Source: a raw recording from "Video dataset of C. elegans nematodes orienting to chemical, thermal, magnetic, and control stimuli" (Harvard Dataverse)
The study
The authors filmed groups of wild-type C. elegans in chemical, thermal, magnetic and control conditions to compare their behavioural strategies, tracking animal centroids by machine vision. This is one recording of many, not chosen for what it shows, and may be uneventful.

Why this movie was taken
It is one diacetyl-gradient assay. Nominally 20-30 day-1 adult N2 worms were placed together in a droplet at the centre of a 10 cm square of agar; they can crawl away only once it is absorbed, at an unrecorded time. Diacetyl (0.1%) was painted along one out-of-view plate edge 25 min earlier; its direction in the image is unknown. Single greyscale USB-microscope view without trajectory overlay: worms are small bright curves that merge in clumps and may leave or re-enter. Only the central ~36 mm is seen (about 56 µm/pixel, inferred). 360 frames, 5 s apart, 0 to 29 min 55 s (inferred, no timestamps); undulations are not resolved. Background subtraction and dimming of static features also dim worms that stay put and leave dark halos around clumps. Fixed lines, scratches or marks are taken as plate features, reflections or pen marks of unknown meaning.

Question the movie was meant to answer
How do worms released at the centre distribute and move over time in a linear diacetyl gradient, and is there any directional bias?

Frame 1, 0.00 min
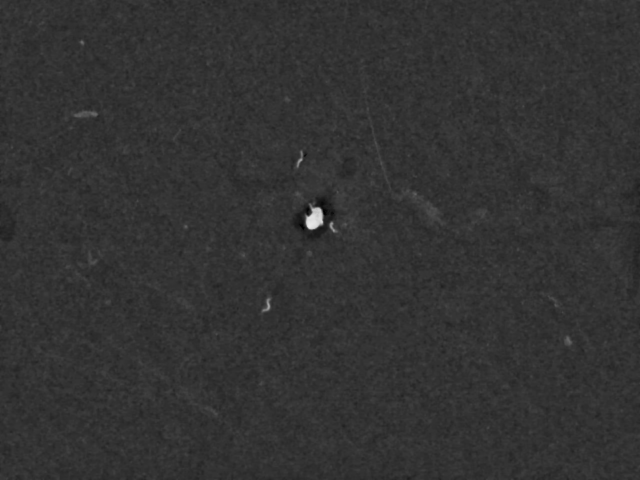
The animals are day-1 adult C. elegans, each about 1 mm long, which crawl by passing dorsoventral bends along the body while surface tension presses them onto the agar. From other work, diacetyl binds the receptor ODR-10 in the paired AWA neurons of the head. Interneurons downstream use the change in odour over time to suppress reversals and sharp turns when concentration rises, and to permit them when it falls; worms can also steer gradually toward the richer side. Animals newly off food usually turn often in a local search as well, which could mask a weak bias. The assay asks whether these decisions add up to a net drift of the group along the gradient.

Most of the group is probably still together at the release point, in a compact mass about 1 mm across that is too merged to count. Residual liquid may be holding them, since swimming worms gain little traction against a droplet's edge. Release has nonetheless begun: a thin process at the mass's edge is probably a worm partly out, one curved worm lies just beside it, and two others are already roughly 3 and 6 mm away on opposite sides. Three animals in one still frame reveal neither heading nor directional bias.

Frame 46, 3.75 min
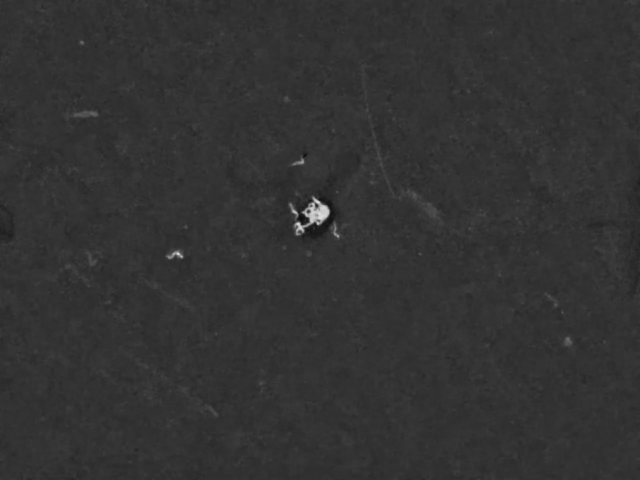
The release group is loosening more than dispersing. From about 1.25 min the compact mass opens into bent, looping bodies with agar showing between them, and it is now roughly 2 mm across. The liquid is probably thinning, so bodies press onto the agar and gain traction, while the remaining film still pulls neighbours together by capillarity. That would explain why worms stretch out at the edge yet mostly stay attached: only one newly separate animal lies clearly beside the group.

The few free worms behave differently from one another. The farther one barely moves at first, crawls a short way outward, then bends round and runs in an arc between about 1.0 and 2.0 min, ending 6-7 mm from where the run began (roughly 100-140 µm/s, ordinary crawling speed). It then turns back briefly and shifts little. The one 3 mm away changes posture and orientation but stays within about 1 mm, and the animal beside the mass hardly leaves. Run-then-linger fits local search as well as odour-guided turning, so one runner shows no group bias.

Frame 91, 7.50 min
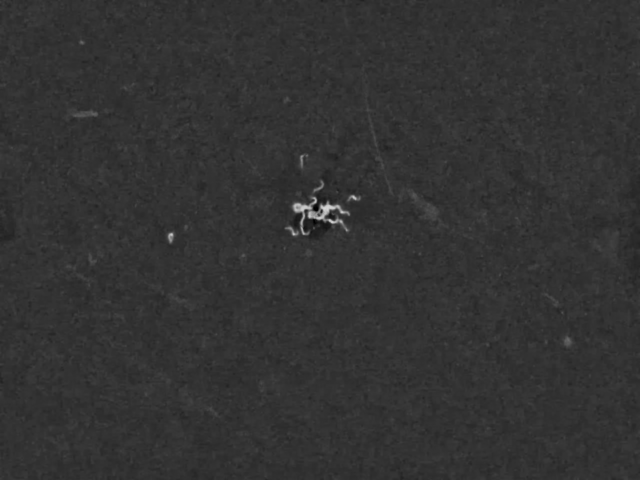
The release group is now breaking up into individual crawlers, after a brief setback. Until about 5.67 min it stays compact, and the worm beside it is back against the mass by 5.00 min, as if residual liquid or contact still held neighbours together. From 6.25 min bodies extend outward, and by 7.50 min the mass is an open tangle about 3 mm across, with three animals free or nearly so on different sides. Further drying probably tipped the balance, letting body bends push against agar rather than slide in a shared film.

The far worm roams within about 1.5 mm and is curled into a tight loop in several views. These look like the omega bends that reorient crawling worms, consistent with turn-rich local search, though a falling odour could also promote turning. The worm 3 mm away shifts before 4.33 min, then holds one hooked posture; it may be quiescent or injured. Exits on several sides show no directional bias yet.

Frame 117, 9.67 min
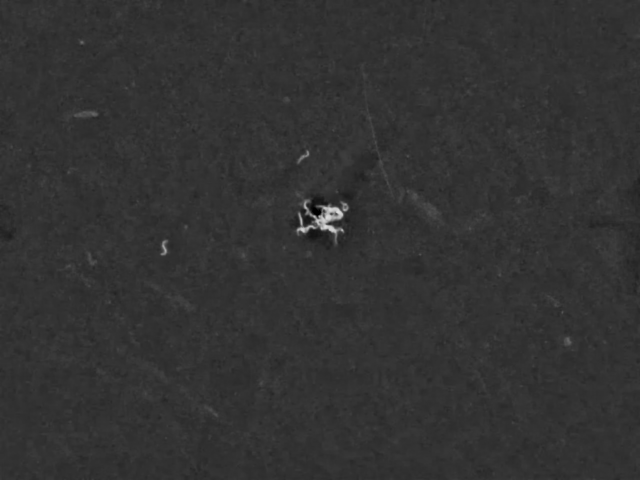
The release group has pulled back together, so the break-up I described at 7.50 min was only temporary, and drying had not yet tipped the balance. By 8.25 min most bodies are looped into a mass about 2 mm across. One worm stays about 1 mm outside but rejoins by 9.33 min, and at 9.67 min the tangle is opening again, with a tightly curled animal at its edge. Capillary pull could hold bodies in contact, but a worm returning across clear agar probably turned or reversed back. Residual moisture or local search could explain that. N2 adults usually aggregate little, so social attraction is less likely.

The far worm alternates between curled and extended shapes within about 1 mm, still re-orienting rather than running. The worm 3 mm away abandons its hooked posture by 7.83 min and then slowly straightens in place, so it is alive and not fully quiescent, though injury remains possible. No net drift reveals the gradient's direction.

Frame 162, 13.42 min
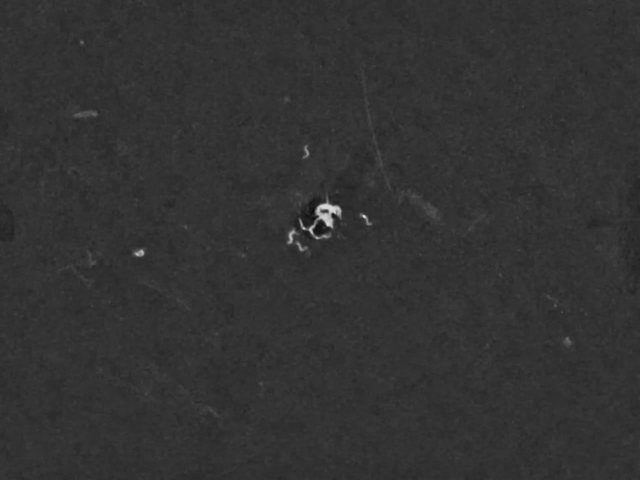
Individual worms are now leaving the release group for longer excursions, but the group holds on to most of its members. At 10.33 min one worm lies about 1.5 mm outside, and it is gone from there by 10.92 min. Another is more than 3 mm from the group's centre at 11.50 min and about 5 mm away at 12.17 min, yet by 12.83 min it is missing while new animals lie at the group's edge. It probably turned and crawled back at a normal pace, although its identity in the crowd is uncertain. Film tension cannot reach that far, so out-and-back local search now explains returns better, even if moisture still binds the core.

By 13.42 min two worms sit beside the mass and one lies opposite, while the rest remain bundled. The far worm wanders and bends within about 1.5 mm. The worm 3 mm away holds its posture until 11.50 min, then re-bends with little travel. Departures on several sides still show no directional bias.

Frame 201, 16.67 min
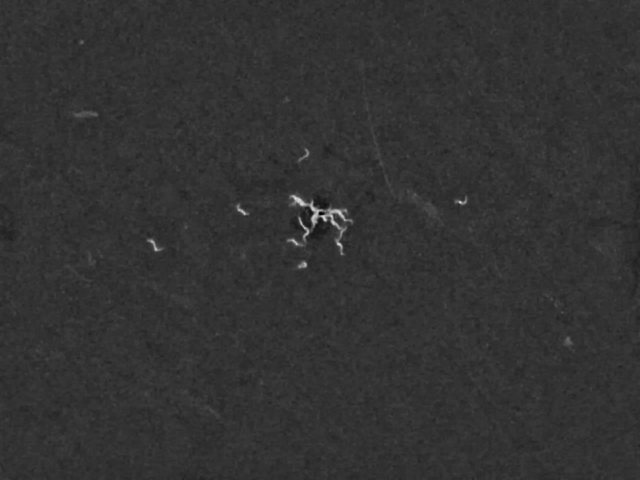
The release group is spreading again, this time by individual crawling: bodies looped into a dense core unfold from about 15.5 min, and by 16.67 min they radiate outward as sinuous shapes spanning about 3.5 mm, many still touching at a hub. Those body waves suggest that most animals now grip the agar, probably because the shared film has thinned. The group pulled back after 7.50 min, so this opening could also reverse.

One departing worm crawls at roughly 80-150 µm/s until 15.00 min, along a curved path with a pause near 14.5 min, then lingers 8-9 mm out, so its outing is an arc rather than a straight run. Another breaks away on the opposite side at about 16.4 min, reaches roughly 200 µm/s and lies 4.5 mm off by 16.67 min, faster than the earlier sustained departures. A third hovers 2-3 mm off and ends curled, perhaps re-orienting. The far worm roams locally, then moves about 2 mm back toward the group after 16.17 min. The worm 3 mm away only re-bends slowly, so its poor travel persists. Departures in opposing directions still favour undirected search over a shared response to diacetyl, though few animals are free.

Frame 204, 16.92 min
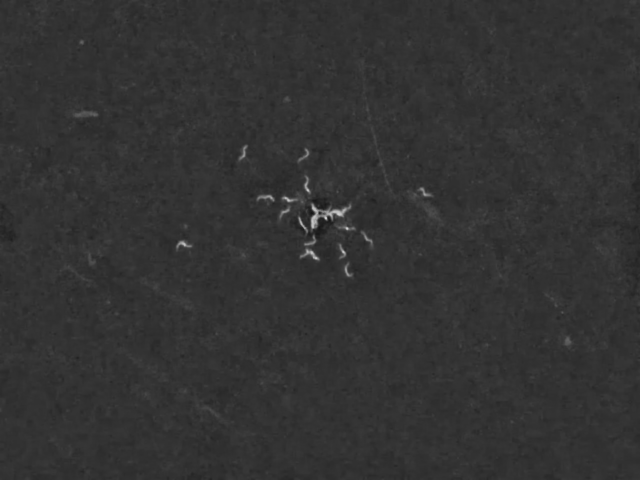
The release group is now scattering, and abruptly: within 15 s, joined bodies separate into about ten individual crawlers around a smaller hub, widening the group from roughly 3.5 to 5.5 mm. Worms that had been strung end to end pull apart, showing that traction on the agar now overcomes whatever held them together, probably the last capillary film. This is a stronger break-up than at 7.50 min, though it could still reverse.

The curled worm closes into a ring, then uncurls and meets animals at the group's edge, as expected of an omega turn. Both outlying worms on opposite sides head inward at about 105-160 µm/s, while the one 4.5 mm out runs sideways at roughly 170-270 µm/s. A shared disturbance such as vibration could rouse separated animals, but it fits poorly here: the sideways runner was already crawling fast and the far worm was already moving inward before the break-up. The worm 3 mm away holds still. Departures in most directions and opposing inward runs reveal no common response to diacetyl.

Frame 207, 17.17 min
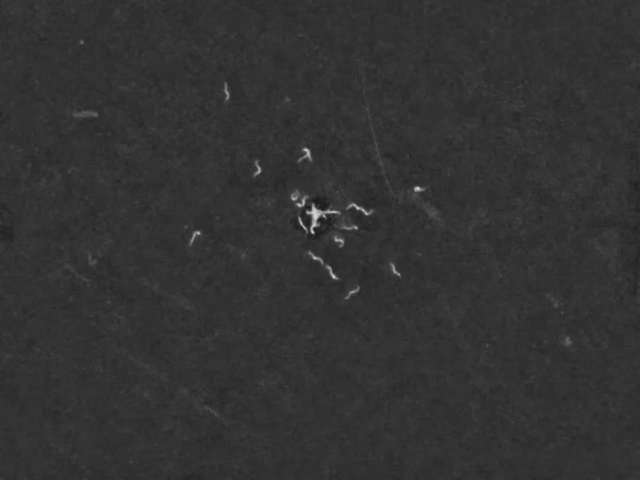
The scatter continues, with free worms now splitting between long outward runs and sharp reorientation. The fast crawler goes from sideways to steadily outward at about 240 µm/s, reaching roughly 8.5 mm from the hub, while another runs out on the opposite side at about 155 µm/s. From other work, worms off food move from turn-rich local search to longer runs after roughly 15 minutes; that shift may be starting in some animals, although arousal by a disturbance would also fit.

Other animals still turn: one beside the hub closes into a ring, probably an omega turn, and another doubles back toward the hub and curls. The inward movement of the two outlying worms has slowed, and the farther-separated activity no longer looks coordinated. A crawler bumps into the weakly moving worm 3 mm out, which does not leave. Several bodies remain joined at the hub, so some adhesion or contact persists. Runs diverge, giving no evidence of shared attraction to diacetyl.

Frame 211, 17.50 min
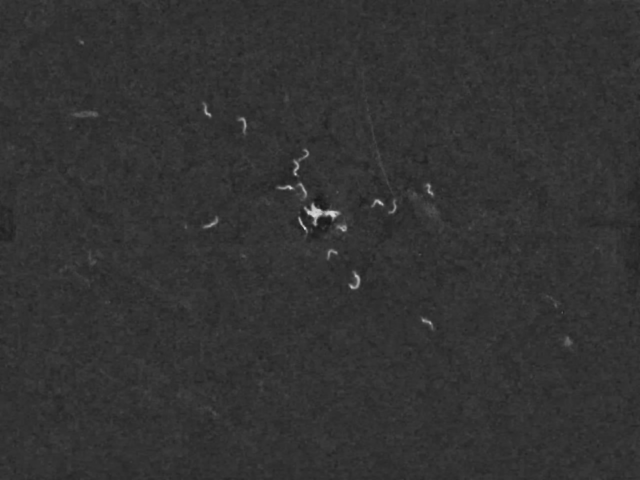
The free worms keep mixing runs with turns, and the fastest crawler weakens my suggestion of a shift to long-range search. It peaks about 10 mm from the hub near 17.34 min, then turns and comes back to about 8 mm at roughly 200 µm/s. Its speed stays high while its heading changes, so arousal would fit as well. Falling diacetyl could also prompt such a turn, but one animal cannot show that. The runner on the opposite side continues outward at about 175 µm/s, and another worm leaves on the fast crawler's side at about 155 µm/s, so headings still diverge.

The ringed worm beside the hub opens within 5 s, as expected of an omega turn. The visitor and the weakly moving worm 3 mm out intertwine, then one heads inward while the other stays, presumably the weak mover. Meanwhile a nearby crawler rejoins the hub, whose spread bodies draw into a denser clump; contact or residual moisture probably still holds that core. One straight worm beside it does not move.

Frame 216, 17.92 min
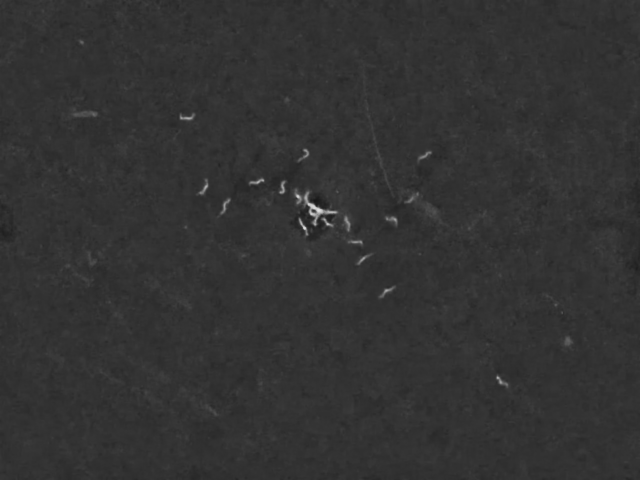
Most free animals are now crawling strongly, but the population spreads by diverging choices rather than a shared heading. The long-distance runner keeps a nearly straight course at about 210 µm/s, reaching some 14 mm from the hub. On the opposite side two worms pass each other: the fast crawler continues back to about 6.5 mm at roughly 175 µm/s, while the other arcs outward to about 9 mm. The straight run is what suppressed turning would produce, whether from rising diacetyl, arousal or a switch to longer-range search; one animal cannot separate these.

Reorientation continues alongside. A worm about 6 mm out curls tightly, reopens within about 10 s and moves inward, probably an omega turn. One thick curved body resolves into two worms that part, so brief contact need not bind animals. The hub's dense core loosens into visible loops and arms, though several bodies still touch. The hooked worm about 3 mm out still stays put. Opposing headings still show no net bias.

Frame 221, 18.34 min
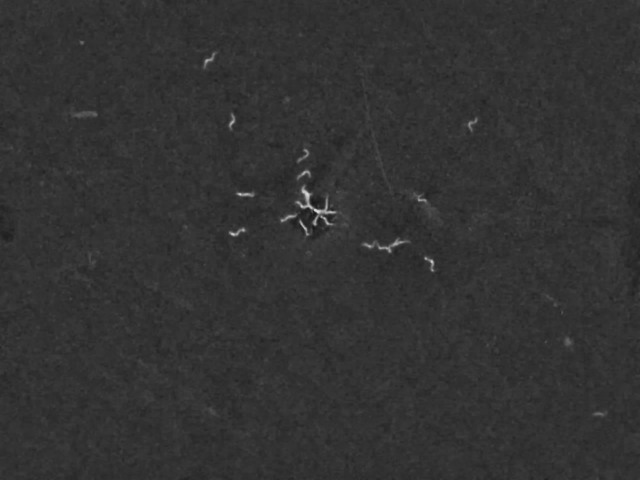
Sharp turns are redirecting crawlers into new runs. The worm about 9 mm out curls tightly near 18.09 min, reopens, and leaves on a new heading at roughly 225 µm/s, the sequence expected of an omega turn followed by a run. Another near the hub curls and reopens within 10 s, then rounds the hub. The farthest runner instead bends its path gradually at about 235 µm/s, reaching nearly 20 mm; that could be odour-guided steering, but spontaneous curving looks the same.

Several other worms touch end to end about 4 mm from the hub, where little droplet film is likely, so chance encounters or tracking may produce contact.

In the hub, a loop unfolds and arms shift on one side, while other arms and the straight worm beside them stay fixed. Sluggish animals may therefore maintain the core as much as adhesion does. Three runs lean toward the hooked worm's side, but others head elsewhere: too few for a bias.

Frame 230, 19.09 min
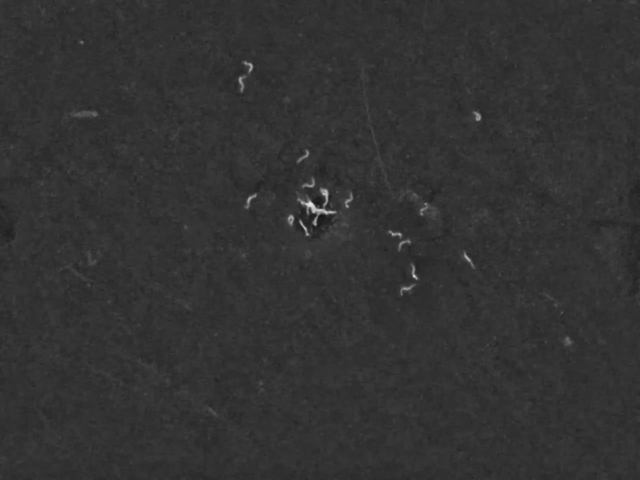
Most free crawlers are now turning back or lingering rather than extending their runs, so the lean toward the hooked worm's side does not last. Two worms there bend sharply, converge at about 200-270 µm/s and touch about 8 mm from the hub at 19.00 min, then lie nearly end to end. A third farther along that side re-bends within about 1 mm. On another side, a worm rings at 18.67 min and reopens heading inward, probably an omega turn. Local search or falling odour could each drive these turns. The farthest runner is no longer seen and has presumably left the view.

The end-to-end chain parts into separate crawlers by 18.84 min, but pairs then re-form, so contact here is transient; chance meetings or trail-following would fit better than adhesion.

Two worms rejoin the hub while another separates from its edge. Its fixed arms and adjacent straight worm stay put as neighbours move, strengthening the idea that sluggish animals sustain the core. No shared heading appears.

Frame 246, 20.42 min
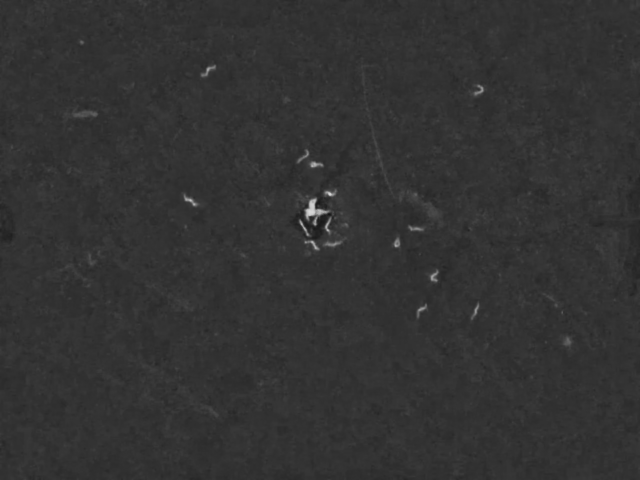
Free worms are still searching back and forth: some excursions bend homeward, while other animals linger or stop well out. One worm leaves past the hooked animal, arcs out to about 6 mm at roughly 110-160 µm/s and curves back beside it, a nearly closed loop made without a lasting stop. On the hooked worm's side, the end-to-end pair separates; one reaches about 13 mm, the other about 9 mm, and both head inward by 20.42 min at about 175-200 µm/s. Falling odour could trigger such turns, but local search predicts them too.

Five worms lie away from the hooked animal's side, a modest skew. They do not advance together: two linger around 7-8 mm, one after curling into a ring, and another crawls to about 10 mm at 50-105 µm/s, then stops completely from about 19.75 min. This gives little support for attraction.

Another worm rejoins the hub, whose radiating bodies at 20.17 min gather into a dense block by 20.42 min, probably lying side by side. Residual moisture could still draw them together, while the unmoving arms and adjacent straight worm again suggest sluggish animals.

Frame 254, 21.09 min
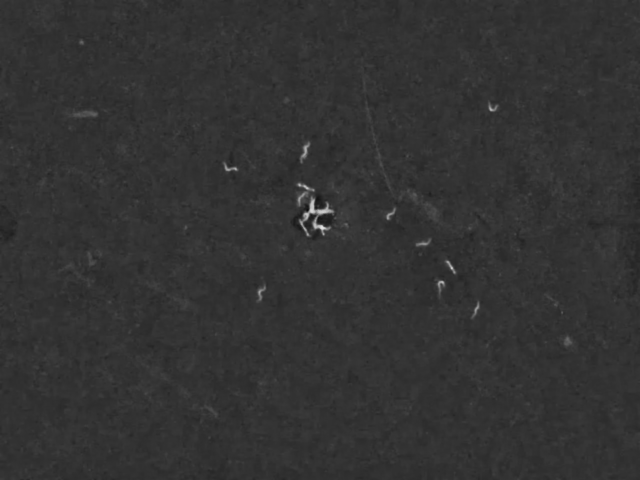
The worms are still searching rather than advancing. One of the two inbound worms on the hooked animal's side curves past the hub at nearly 5 mm, at about 160 µm/s. The other first turns, then runs inward at roughly 250 µm/s. Inward headings therefore need not mean homing.

Close to the hooked worm, its neighbour crawls toward the hub, curls into a ring at 20.84 min, then reopens and meets the hooked animal again, probably after an omega turn. Two pairs across the hub touch and part within about 10-20 s, so contact there remains brief. The animal stopped 10 mm out stays put; with worms on that side diverging, the modest skew still does not become shared drift.

The hub's dense block opens into loops as one worm apparently travels around its edge. The adjacent straight worm and parts of the core stay fixed, consistent with sluggish members sustaining the clump.

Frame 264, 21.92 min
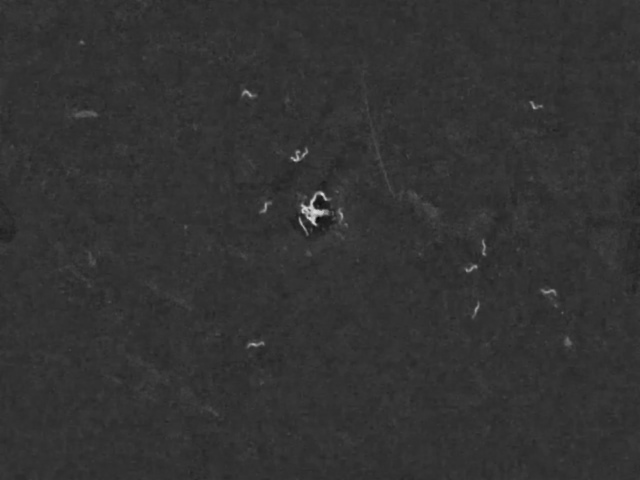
The worms are dispersing outward in several directions at once, which looks more like spreading search than a shared advance, although the spread is uneven. Five free animals end farther from the hub than they began. One beyond the hub reaches about 14 mm at roughly 115-165 µm/s after crossing close to a neighbour, and its companions slow near 9-10 mm beside the one still stopped. Another, on a different heading, curves out to 14 mm. A third backtracks about 1 mm within 5 s, then leaves on a new outward path, as a reversal or sharp turn would produce; head direction is not resolved.

Returns continue too. The worm that probably skirted the hub turns in and reaches its edge by 21.67 min at about 125-135 µm/s, so it had not left for good. Another briefly leaves the hub and apparently rejoins; by 21.92 min one is 2-3 mm out.

The hooked worm and its visitor stay in contact, showing that some encounters persist. The hub's straight worm remains still. The skew is growing: animals beyond the hub lie on average about 4 mm toward the more populated side, with roughly two there for each one opposite. Odour-guided drift could produce this, but so could a few independent long runs.

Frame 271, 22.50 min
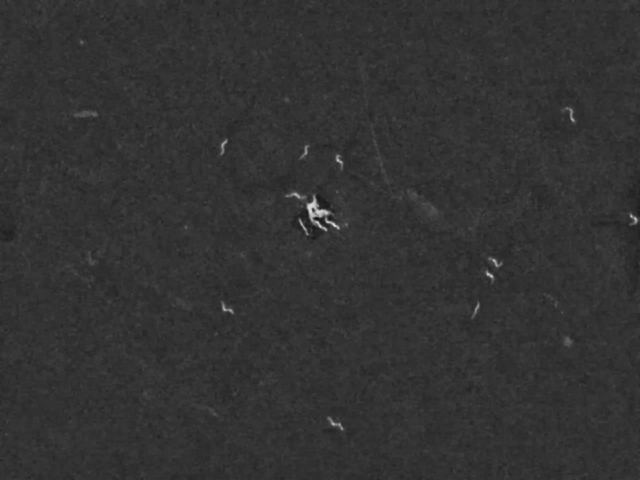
The worms are still spreading by individually changing course, not by following one heading. One leaves the hub's hooked-worm side at roughly 170-280 µm/s, then turns through about a right angle near 22.17 min and keeps crawling. Another backtracks about 1.5 mm, forms a ring at 22.34 min, then reopens and resumes its inward course: probably a reversal coupled to an omega turn. Two others run outward on divergent paths at about 180 µm/s, reaching some 12 and 18 mm.

The hooked worm's long contact ends as the pair stretches end to end and parts by 22.34 min. Its presumed visitor reaches the hub, curls and reopens beside it. A worm leaving the hub stops about 3 mm out, so departure need not start a long run.

At the hub, loops give way to two parallel, wavy arms while the straight worm stays still, as expected of active bodies shifting around sluggish ones. The farther of the two outward runners is on the more populated side, so the average position of free worms has moved about 5 mm that way. With headings this mixed, a few long runs rather than shared movement account for much of the skew.

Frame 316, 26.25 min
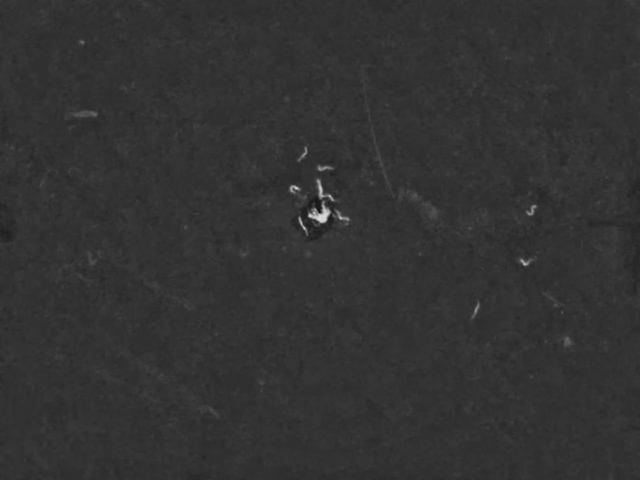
Outward spread peaks and then shrinks. Worms beyond the hub average about 10 mm out until about 24 min, but the number free and in view falls from about nine to about four by 26.25 min, as some leave and others turn home. Two vanish at the view's edge on the side where worms were already more numerous, the second only after hovering there for about a minute, and a third leaves by a different edge. The view therefore increasingly retains turners and sluggish animals, making visible occupancy a poor measure of attraction. The two exits on one side could fit odour-guided runs, but they are too few to establish a bias.

About 12 mm out, two worms repeatedly curl and reopen but travel little, while the stopped one keeps its posture after six minutes. A worm about 4 mm from the hub closes into a ring at least four times within 80 s without leaving, so a tight coil does not always launch a new run as an omega turn would; it later returns toward the hub. Elsewhere one animal turns inward at roughly 165 µm/s and reaches the hub's edge. Another wanders, then lies ringed about 2 mm from it.

The hub loops, packs densely by 25.67 min, then extends bodies again. Its formerly fixed arms have rearranged, so those animals were slow rather than immobile; active worms gather there too, perhaps through contact or residual moisture. The straight worm beside it alone stays put.

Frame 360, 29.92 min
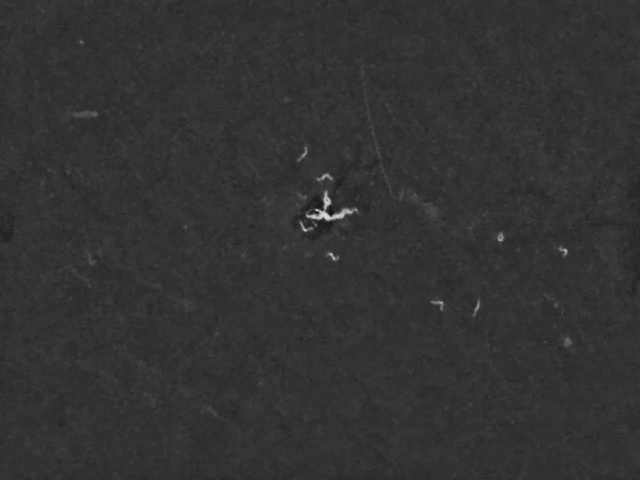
The worms end the recording still in a turn-rich search, with exits and returns offsetting each other and many bodies still at the release point. One animal enters at the view's edge at about 27.2 min and crawls toward the hub at about 120 µm/s, so loss from view need not be permanent commitment to the odour. By 28.9 min it touches a worm beside the hub; an animal then skirts the hub and runs out across it at about 150 µm/s, ending about 8 mm off beside the stopped worm. The smooth path makes this probably the same individual, which would mean it passed the clump rather than homing to it.

To one side of the hub, three animals bunch by 28.09 min, one ringed as in an omega turn, and at least one probably rejoins the hub. Another leaves the opposite side, but is gone 35 s later, presumably back. The two distant turners part: one drifts inward to about 10 mm and curls, the other reaches about 14 mm.

The side that was already more populated now holds all four of the distant worms, a clear excess. One of them has not moved for ten minutes and the others head differently, so this is still not convincing attraction. The stopped and hooked worms hold their postures, whereas the hub's straight worm finally appears bent, unless a neighbour overlaps it; it was probably quiescent rather than dead.

